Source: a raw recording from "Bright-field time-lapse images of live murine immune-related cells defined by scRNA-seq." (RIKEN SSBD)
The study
The depositors filmed single live mouse cells without labels, then isolated each with an automated cell picker and profiled it by single-cell RNA sequencing, which gave its type. One set covers three cell lines (T cell, leukemia, hematopoietic progenitor); another covers primary blood CD4+ T, CD8+ T and B cells.

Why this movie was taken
It is one of many recordings pairing a cell's appearance over time with its sequencing-defined type. This cell was assigned to the hematopoietic progenitor line; the three lines were apparently imaged as a mixture (inferred from the file name). Greyscale bright field, Nikon Ti2-E inverted microscope, 20x objective, one focal plane; brightness is optical contrast and depends on focus, not a reporter. 30 frames, 1 min apart, 0 to 29 min. The field is a 32 x 32 µm crop, enlarged 4x to 0.08 µm per pixel, so fine detail is limited; contrast is fixed. The crop appears re-centred on the cell in each frame (inferred), so travel cannot be measured. No treatment, stimulus or control is recorded; medium, temperature and substrate are unknown.

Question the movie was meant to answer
No specific question is stated for this cell; what do its outline, surface and internal texture look like over 29 min, and do they change?

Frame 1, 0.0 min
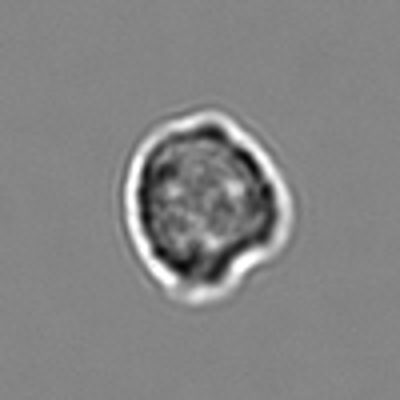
This is a single mouse hematopoietic progenitor-line cell, a blood precursor type that generally grows in suspension or attaches only weakly. In such cells a large nucleus typically fills most of the volume, leaving a thin layer of cytoplasm with mitochondria and vesicles. Under the membrane, a cortex of actin and myosin II sets the shape: cortical tension rounds the cell, while local actin polymerisation, or pressure where the cortex is weak, pushes the surface outward. The recording asks how stable that outline and interior are over 29 minutes without a known stimulus; sequencing supplies the identity, which appearance alone could not.

The cell, about 11 by 13 µm inside its optical rim (13 by 15 µm with the rim), is intact but not at a relaxed sphere. Its surface bulges broadly at one end and more gently at the other, and a concave notch about 0.6 µm deep separates the larger bulge from the neighbouring flank. Tension alone would smooth this away, so the cortex is probably active and uneven, as in slow ruffling or early polarisation; a single frame cannot exclude a fixed deformation. The sharp, unbroken margin and mottled interior give no sign of lysis or fragmentation. Small bright and dark spots are probably organelles or vesicles, but without labels neither they nor the nuclear boundary can be identified securely.

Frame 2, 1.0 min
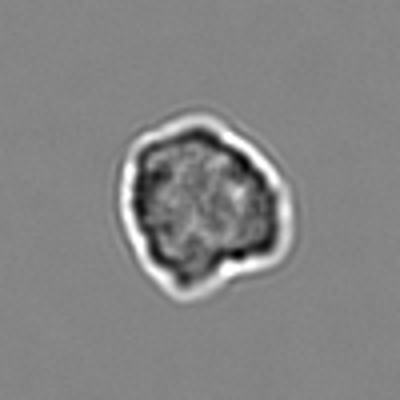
The cortex is actively remodelling: within one minute the progenitor has redistributed its surface protrusions, which makes the fixed deformation left open earlier unlikely. The broad bulge beside the notch has narrowed to a blunt point, while the flank across the notch has pushed out by roughly 1 µm into a squarer lobe. A new shoulder has also appeared on the opposite side of the cell. The notch itself persists and is slightly deeper, because the bulge on one side draws in by about 1 µm as the flank on the other advances.

Overall size barely changes, so cytoplasm is probably being shifted between lobes, with some regions of cortex contracting through myosin II as others yield to pressure or extend by actin polymerisation; the images cannot separate these two.

A dark patch near the new shoulder and a bright spot on the far side keep roughly their places, arguing against a large roll of the whole cell. Other bright spots fade, which could be organelles moving or merely leaving focus.

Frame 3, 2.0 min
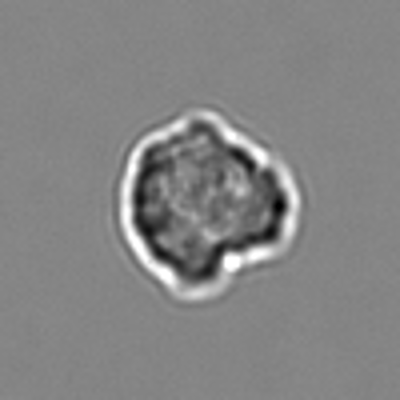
The progenitor keeps redistributing its surface into separate lobes, still without a settled front or rear. The blunt point beside the notch has broadened into a rounded knob, and the notch has deepened to about 1 µm and sharpened. Across it, the flank lobe has pushed outward by about 0.6 µm while its corner nearest the notch pulled in by a similar amount. A new small indentation marks the lobe's other edge, and the next protrusion along the margin has become a narrower peak.

Lobes bounded by indentations suggest cortex held or contracted by myosin II between regions that yield to pressure or are pushed out by actin. The flank lobe's fairly even interior fits organelle-poor cytoplasm, but both mechanisms allow that, and one-minute sampling would miss the rapid swelling typical of blebs.

The opposite flank stays smooth, moving out only as one broad curve, so lobing is local. The bright interior spot holds its place, again arguing against a large roll, but the dark patch has faded and is no longer a useful landmark.

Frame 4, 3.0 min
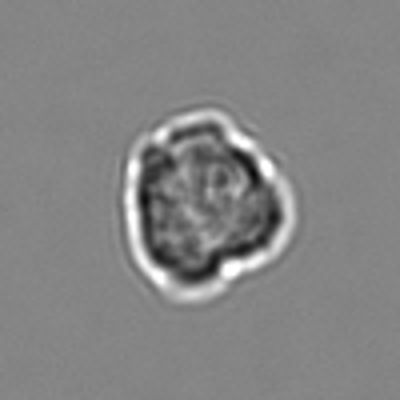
The progenitor is starting a new surface lobe while an older one recedes, so its protrusions turn over within a minute or two. The narrow peak has widened from about 3 to 5 µm into a flat-topped cap. A fresh indentation now separates the cap from a small corner lobe on the previously smooth flank, so remodelling is no longer as local as I described.

Meanwhile, the flank lobe's outer corner has pulled in by roughly 1 µm, and the notch beside it has become shallower without disappearing. Retraction here alongside expansion elsewhere fits cytoplasm moving between areas of tighter and weaker cortex, probably under myosin II tension.

A pale arc lies beneath the cap. In blebs, old cortex can remain beneath detached membrane, but the arc could equally be a nuclear edge or an optical fringe, and actin-driven ruffling remains possible. The cell still has no settled front, and its margin remains intact.

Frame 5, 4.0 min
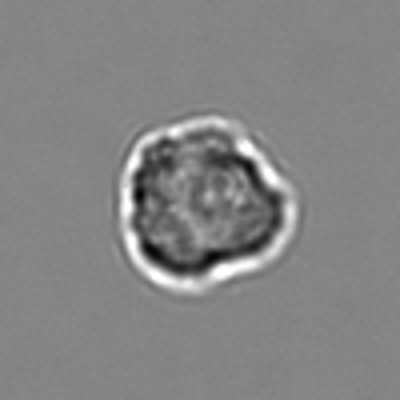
The progenitor is partly drawing its lobes back in and becoming more compact. The cap and the knob beside the notch have each receded by under 1 µm, so the cell's long dimension shortens from about 15 to 14 µm while its width grows only slightly. The notch is now a gentle concavity, and the indentation between the cap and corner lobe has almost smoothed out, probably because myosin II tension is regaining control there.

Rounding is not uniform: the margin between the cap and the flank lobe has flattened, leaving that lobe with a sharper corner.

The pale arc beneath the cap has broken up, and grainy texture now fills the space. In blebs, cortex re-forms under the membrane and the bulge is pulled back within a minute or two, so this fits a healing bleb, though a withdrawing actin ruffle or a focus change could look similar. A small ring-like structure deeper inside keeps its place, so the surface is remodelling without the cell rolling much.

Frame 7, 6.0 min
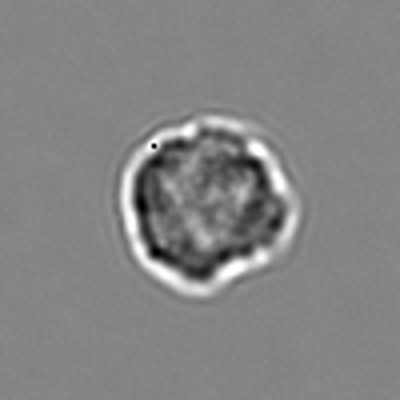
The progenitor continues to round up partially, but by re-forming lobes at the same sites. Over the first minute the cap narrows into a peak and its flank-lobe side pushes out by about 0.5 µm, while the notch sharpens as the flank lobe becomes squarer. By the next minute the cap is a low dome with an abrupt step at its edge, and the margin between it and the flank lobe fills out only slightly, by about 0.2 µm. The flank lobe's corner near the notch has drawn in by about 0.4 µm, while the knob across the notch tapers to a blunt point.

The cap's return weakens my reading of a single healing bleb. Repeated yielding of a weak cortical patch would explain it, with myosin II tension probably holding the indentations on either side; renewed actin-driven ruffling remains possible.

The ring-like structure is no longer resolvable and the interior looks softer, so organelle movement cannot be separated from defocus. The isolated black dot in the rim is probably pixel overflow, not a granule.

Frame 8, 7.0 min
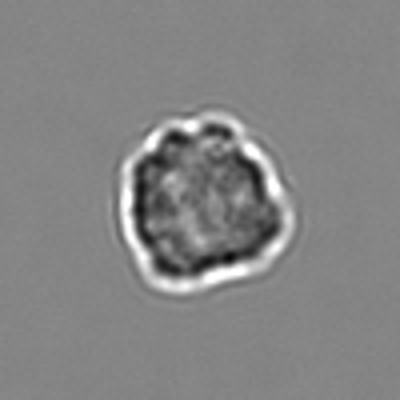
The progenitor stops rounding and breaks its surface into lobes again, most clearly around the cap, while overall size stays about 14 µm. The cap narrows from roughly 4.5 to 3.5 µm and bulges more steeply. Beside it, the smooth margin pushes out by under 1 µm into a second small lobe, near where the corner lobe stood at 3 minutes. The step between them is now a cleft, with another indentation on the new lobe's far side. This return supports a persistently weak cortical region, with myosin II probably holding the clefts; actin-driven ruffles remain possible.

At the opposite end, the knob's point draws in by about 0.6 µm as its bulge broadens and shifts away from the notch. The flank lobe shifts the other way, toward the notch, by about 0.5 µm. Filled from that side, the notch flattens almost completely, so it is not a permanent constriction.

A ring-like spot now lies beneath the cap. It could be a vesicle entering the lobe or simply coming into focus, and I cannot link it to the earlier ring.

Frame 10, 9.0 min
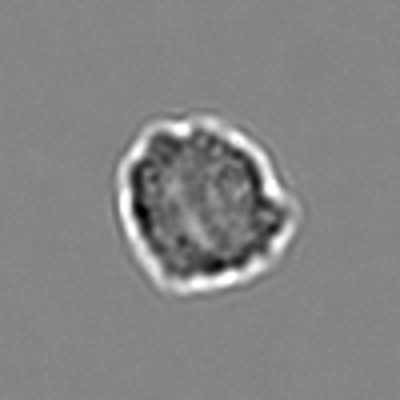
The progenitor withdraws its cap while the flank lobe sharpens, so no single region stays dominant. Over the first minute the cap shifts toward the small lobe beside it, squeezing that lobe and deepening the cleft between them. By the next minute the cap has sunk by about 0.75 µm and the small lobe has spread by about 0.5 µm into a wider shoulder; the cleft remains but is broader. Meanwhile the flank lobe's tip sharpens and reaches outward by about 0.3 µm as the margin on its cap side draws in by nearly 0.5 µm, leaving an abrupt indentation.

That pairing suggests local myosin II contraction beside a protruding site. The pointed form looks more like an actin-supported ruffle than a rounded, pressure-driven bleb, but a folding or partly retracting lobe could look similar. A pale spot inside the lobe may be a vesicle or a membrane fold.

The former notch has filled out to a nearly straight margin and the knob has become a blunt corner, so indentations turn over as lobes do. Overall size changes little, and the margin remains intact.

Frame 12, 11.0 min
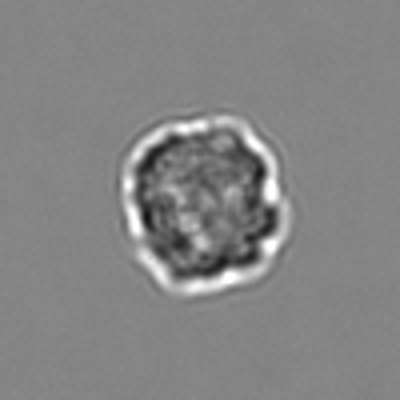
The progenitor draws its flank lobe back in stages, becoming less elongated toward that side but not smoother. In the first minute the tip blunts by about 0.6 µm while the indentation on its cap side barely fills; in the second, that indentation deepens to about 0.7 µm. Over the two minutes the cell shortens by roughly 0.7 µm along the flank lobe's axis, while its cap-to-knob length grows by a similar amount. What remains is a low, rounded lobe about 4 µm wide, pinched on both sides by this indentation and a new one nearer the knob. A smooth dome between narrowed edges fits yielding cortex bounded by myosin II contraction, so it weakens my earlier preference for an actin-supported ruffle, though a folding ruffle could still collapse this way.

Remodelling continues elsewhere. The cap sharpens, then broadens, and the old notch reappears, consistent with recurrent weak or contractile sites. A small new indentation also interrupts the long smooth flank beside the knob, so that cortex is not permanently quiet.

Deep in the cell, a pale streak resolves into two bright spots in nearly the same place. These could be vesicles or a focus change, but they again argue against a large roll.

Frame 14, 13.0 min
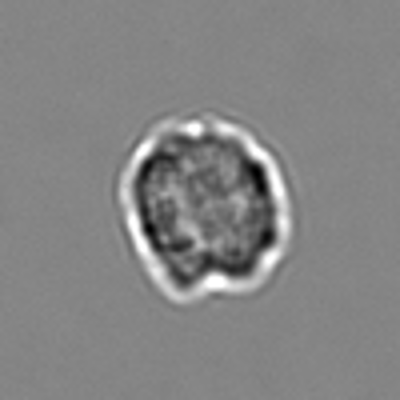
The progenitor moves its main activity back to the knob and notch while the flank lobe merges into the cell body. During the first minute the indentation on the lobe's cap side fills out, leaving a nearly straight margin, and the notch deepens. In the second, the notch becomes a sharp fold about 0.7 µm deep: the knob extends by about 0.5 µm into a wedge, partly reversing the earlier shortening, and the cortex on the flank side swells by about 0.7 µm, shifting the fold toward the knob. Myosin II probably holds the cortex at the notch as cytoplasm enters the regions on either side, although actin polymerisation could extend them too.

The notch's return near its old site supports a recurrent contractile region rather than a permanent constriction. By contrast, the indentation on the long flank beside the knob has smoothed out. The cap broadens into a dome, then a small indentation reappears at its edge. Although this roughly faces the notch, both sites have come and gone separately, so they are not evidence of a cytokinetic furrow.

A dark patch near the knob stays in place, again arguing against a large roll.

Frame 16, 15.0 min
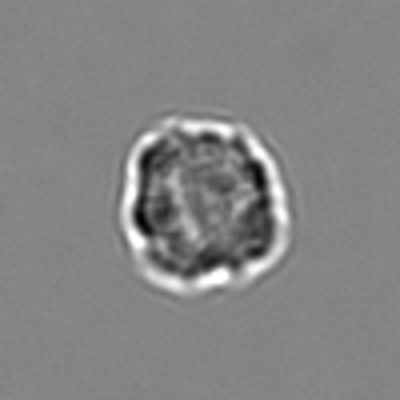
The progenitor pulls its knob back and spreads the bulge sideways, becoming more compact again. Most of this happens in the first minute: the wedge's point withdraws by roughly 0.5 µm and becomes a broad, rounded bulge as the notch opens. By the second minute the notch is only a gentle concavity, while a small indentation returns on the long flank beside the knob. Cytoplasm is probably pushed along the edge as myosin II tension relaxes at the notch and rises on that flank; disassembly of supporting actin could also let the wedge collapse. The notch's reopening further weakens any cytokinetic reading.

At the opposite end, the indentation fills in as a small squared corner appears, then that corner blunts, leaving a flatter cap.

A pale patch deep in the cell lengthens into a streak of about 5 µm, perhaps a nuclear edge or cytoplasm coming into focus. The dark patch I used near the knob has faded while another nearby darkens, so it was a poor landmark.

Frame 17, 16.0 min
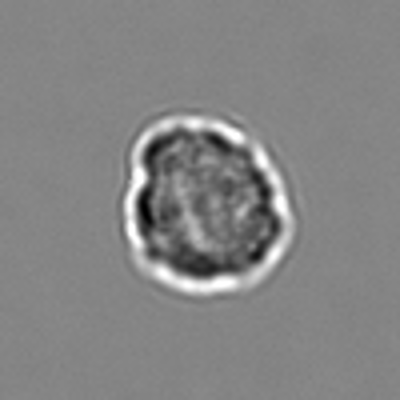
The progenitor moves its surface activity to the flank lobe and the long, often smooth flank as the notch closes. The old notch fills out by roughly 0.5 µm, so the knob merges into one smooth curve, while the flank lobe, which had merged into the cell body, re-emerges as a blunt point extended by about 0.3 µm. On the long flank, a distinct new indentation forms nearer the cap, and the cap's squared corners give way to a broad dome that spreads toward it.

Overall size hardly changes, so cytoplasm is probably being shared among these sites as myosin II tension relaxes at the notch and rises at the new indentation. The point could equally be supported by local actin polymerisation. The flank lobe's return supports a recurrently weak or protrusive site.

The pale streak deep in the cell persists, now curving slightly at its knob end, which fits a nuclear edge better than a passing focus change, though neither is settled.

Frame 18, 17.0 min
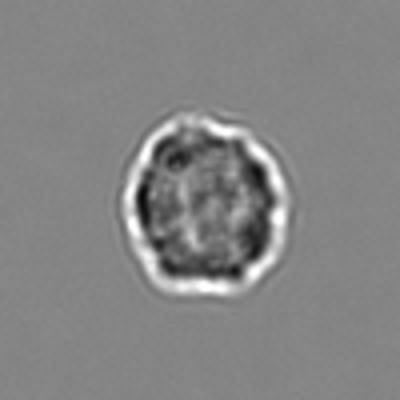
The progenitor draws its flank point back and evens out its long flank, while small lobes form elsewhere. The point retracts by roughly 0.8 µm as the margin on its cap side bows outward by about half as much. The distinct indentation on the long flank disappears after one minute, partly because the neighbouring shoulder of the cap pulls in by about 0.7 µm and partly because the indented cortex itself moves out by about 0.4 µm. That suggests myosin II tension eases at the indentation as the shoulder contracts, so this was not a stable constriction.

The rest of the cap becomes a narrow, pale-edged peak with a dent beside it, perhaps a small ruffle or a bleb. At the opposite end, the knob changes from a smooth curve to a flat edge with squared corners.

A dark ring with a paler centre, about 2 µm across, now stands out beneath the cap. It could be a vacuole, possibly a macropinosome from a closed ruffle, but a faint darker patch was already there, so an existing organelle coming into focus is equally possible. The deep pale streak persists, though more broken, which still argues against a large roll.

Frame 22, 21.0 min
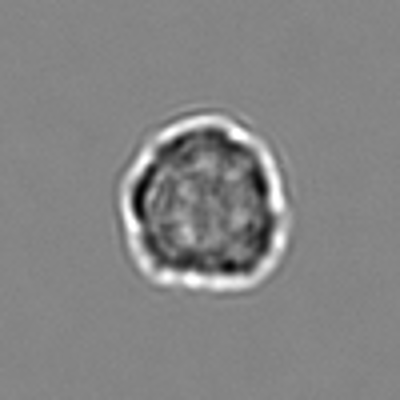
The progenitor pushes its cap out toward the long flank, then draws it back, so this cortical site keeps cycling. At 18 minutes the cap is a broad, squared lobe with an indentation on each side. By 19 its shoulder has retracted by about 0.9 µm as the cap's centre bulges out by a similar amount, and by 20 both indentations have filled, leaving the roundest, smoothest outline so far. The long-flank indentation's return suggests that tension fluctuates at a recurrent site, with myosin II cinching the lobe's base.

Activity then shifts. The knob rounds, then flattens again with squared corners, and at 21 minutes a new indentation marks off a low bulge near the old flank lobe. The cell stays about 13 to 14 µm across, with no lasting front.

The dark ring stays beneath the cap at 18 minutes, then blurs and is lost, so its fate is unknown. The deep streak briefly reaches the long-flank indentation before breaking into patches, which fits a nuclear edge or an infolded surface. A bright patch at its knob end shifts only slightly, again arguing against a large roll.

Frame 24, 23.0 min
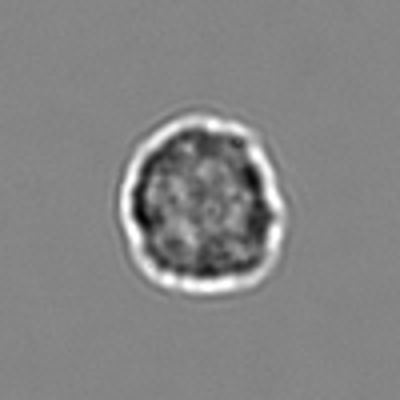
The progenitor turns the knob's flat edge into a rounded bulge while building a new shoulder on the cap, again without committing to a front. At 22 minutes the middle of the knob's edge pushes out by about 0.3 µm as one corner pulls in by about 0.4 µm, leaving a step. By 23 minutes that step has filled into a smooth curve. This order fits a brief imbalance of cortical tension, with cytoplasm probably entering the yielding stretch, although actin-driven extension is possible.

The indentation near the old flank lobe flattens, then returns beside a small point. On the same side, the cap's squared shoulder persists as the margin below it draws in, suggesting renewed myosin II contraction there.

A bright streak of about 2 µm appears near the old flank lobe at 22 minutes and is gone by 23; it could be a membrane fold or a passing focus change. A small ring now visible deep inside may be a vesicle, but cannot be linked to earlier rings. The bright patch toward the knob roughly holds its place, so these are surface changes rather than a large roll.

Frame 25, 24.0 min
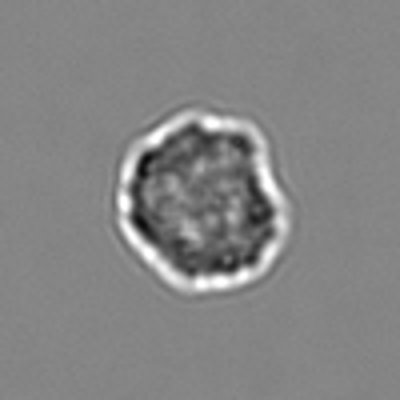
The progenitor breaks its smooth outline into several angular lobes within one minute, the opposite of the smoothing at the knob in my last note. The largest inward change is at the knob's long-flank side, where a rounded corner pulls in by roughly 0.6 µm and leaves a straight edge. The knob's other side retracts less, so its broad bulge narrows. Meanwhile, the cap's shoulder and the old flank lobe push outward by about 0.5 µm, turning the margin between them into a clear concavity, and a shallow indentation returns where the cap meets the long flank.

Overall size hardly changes, so myosin II contraction around the knob probably displaces cytoplasm toward the cap and flank lobe, although actin polymerisation could extend those sites independently.

Small bright spots now stand out in the flank lobe and near the knob, while the small deep ring is lost; vesicle movement cannot be separated from defocus. The bright patch toward the knob stays put, again arguing against a large roll.

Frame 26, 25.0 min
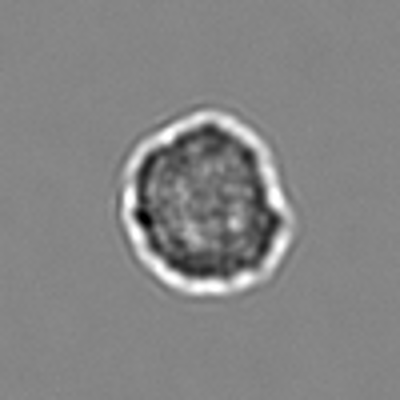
The progenitor reverses part of the last minute's lobing: its cap and knob become smoother while protrusion is concentrated at the flank lobe. The cap's squared shoulder pulls in by roughly 0.5 µm as the cap's centre pushes out by a similar amount, leaving a blunt central peak. The concavity below the shoulder becomes shallower, and the sharpest dent now lies right beside the flank lobe, which narrows into a point. The knob's straight long-flank edge bows outward again, by about 0.3 µm, into a broad curve.

With overall size nearly unchanged, cytoplasm probably refills the knob and cap centre as myosin II tension relaxes there and tightens the cap's shoulder. The flank point could be an actin-supported ruffle, or simply a corner left between margins under tension.

The long flank keeps its shallow indentation near the cap, and a compact dark spot sharpens just inside a slight bend lower down, perhaps a granule or an optical effect of the bent surface. The bright spot near the knob is lost, but the deeper bright patch stays put, so the surface is remodelling without a large roll.

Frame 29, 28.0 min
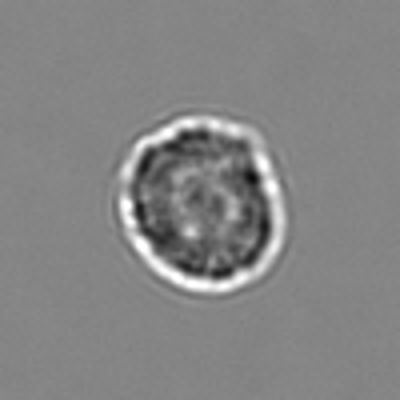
The progenitor withdraws its flank point within one minute, by roughly 0.6 µm. It then keeps trading small corners around the rest of its margin, so that protrusion did not become a front. The neighbouring margin on the cap side bows outward only at 27 minutes, after the retraction, which suits a collapsing actin-supported ruffle or a contracting lobe followed by redistribution of cytoplasm.

The cap broadens into a smooth dome by 27 minutes, then squares off again at its shoulder by 28 with an indentation below it. The long-flank indentation near the cap also returns, again suggesting recurrent myosin II contraction at these sites. A small corner on the knob's long-flank side appears at 27 and is gone at 28.

The dark spot beside the long flank fades by 26 minutes, and another darkens inside the new shoulder indentation; each could be a granule passing through focus or an optical effect. The bright patch toward the knob condenses but stays put, while pale texture surrounds darker central patches, possibly nuclear structure or a focus change.

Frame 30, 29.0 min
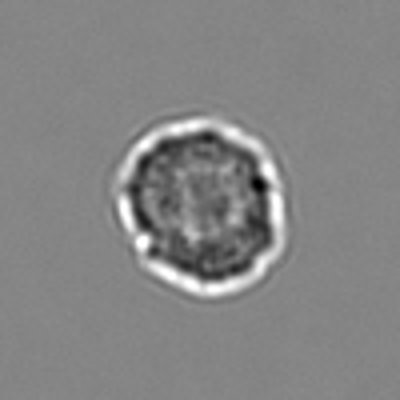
The progenitor ends the recording still remodelling its cortex, exchanging the cap's broad shoulder for a blunt central peak and pinching a sharp new dent, about 0.5 µm deep, into the lower long flank. The shoulder pulls in by roughly 0.4 µm, while the indentation where the cap meets the long flank fills outward. Near the old notch, a shallow indentation leaves a squared corner on the flank-lobe side. With overall size almost unchanged, myosin II tension has probably shifted between these sites and redistributed cytoplasm, although local actin assembly could also form the corners.

A compact bright spot sits in the new dent. The cell's earlier indentations brighten in the same way, so this is more likely light focused by the inward-curving surface than a bleb.

The dark spot below the shoulder sharpens even as the indentation there smooths, which leaves a granule possible. The bright patch toward the knob dims but keeps its distance from the centre. Over 29 minutes, the cell's interior pattern has turned slowly by about 30°, mostly before 21 minutes, without a large roll. The surface shows recurrent activity without a lasting front, division or visible loss of integrity.

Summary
This hematopoietic progenitor-line cell remodels its surface throughout the recording without establishing a lasting front. In such cells, an actin-myosin II cortex generally balances internal pressure: contracted cortex indents, while weak cortex or local actin assembly protrudes. These forces are inferred here, since nothing is labelled.

The cell starts elongated, about 11 by 13 µm inside its optical rim, with a knob and a notch that deepens to about 1 µm at 2 min. Lobes change within one minute; by 4 to 8 min the cell is less elongated, although its cap and flank lobe keep re-forming. The flank lobe sharpens at 9 min and is drawn back by 11 min. The notch nearly vanishes at 7 min, folds sharply at 13 min and fills out by 16 min. The cap cycles again from 17 to 20 min, when the outline is roundest. After smoothing at the knob by 23 min, lobes return at 24 min, and the flank point retracts by 26 min. The cell ends about as elongated as it began but with a smoother outline, and a fresh dent is forming.

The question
The movie answers this partly. The outline clearly changes: it is elongated and notched at 0 min, nearly isotropic but lobed at 6 min, folded at 13 min, roundest at 20 min and mildly elongated with small corners and one sharp dent at 29 min. Individual sites move by about 0.3 to 1 µm per minute, while projected area varies by only a few percent. Indentations are generally shallower after 17 min than before. The margin stays unbroken, with no visible division or lysis.

The interior stays mottled while its spots, rings and patches vary. Its overall pattern turns slowly in the plane, by roughly 30° by about 20 min, then partly back. One focal plane cannot separate organelle movement from focus, locate the nucleus securely or measure volume. Re-centring hides migration. Three other cells of this line in the dataset also lobe, one with a larger bulge and one staying mostly round, so this cell cannot define what distinguishes progenitors.

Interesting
1. The cap, flank lobe and notch return near earlier positions, although the notch hardly recurs after 16 min. The outline pattern drifts in the same sense as the interior, and shapes 20 min apart match better once that turn is allowed for. These may therefore be weak or contractile cortical sites carried with a slowly turning cell. Confidence is moderate, because the turn is estimated from unlabelled texture. Fast three-dimensional imaging of membrane, F-actin and myosin II, with a nuclear landmark, would test this.

2. Some retractions accompany nearby expansion, as at 17, 19 and 24 min, while the projected area changes little. Pressure may couple distant regions of cortex, but confidence is low to moderate: independent actin protrusions could coincide, and the paired movements are not always equal. Correlating edge velocities, with volume imaging and separate myosin II or Arp2/3 inhibition, could distinguish these explanations.

3. A dark ring about 2 µm across stands out beneath the cap at 17 to 18 min, following nearby surface activity. It could be a macropinosome, which in immune cells span 0.2 to 10 µm [PMC9630563], or another vacuole, but confidence is low, because a darker patch was already present and the ring later blurred. Fluorescent-dextran uptake with membrane imaging in three dimensions would test whether it encloses external fluid.

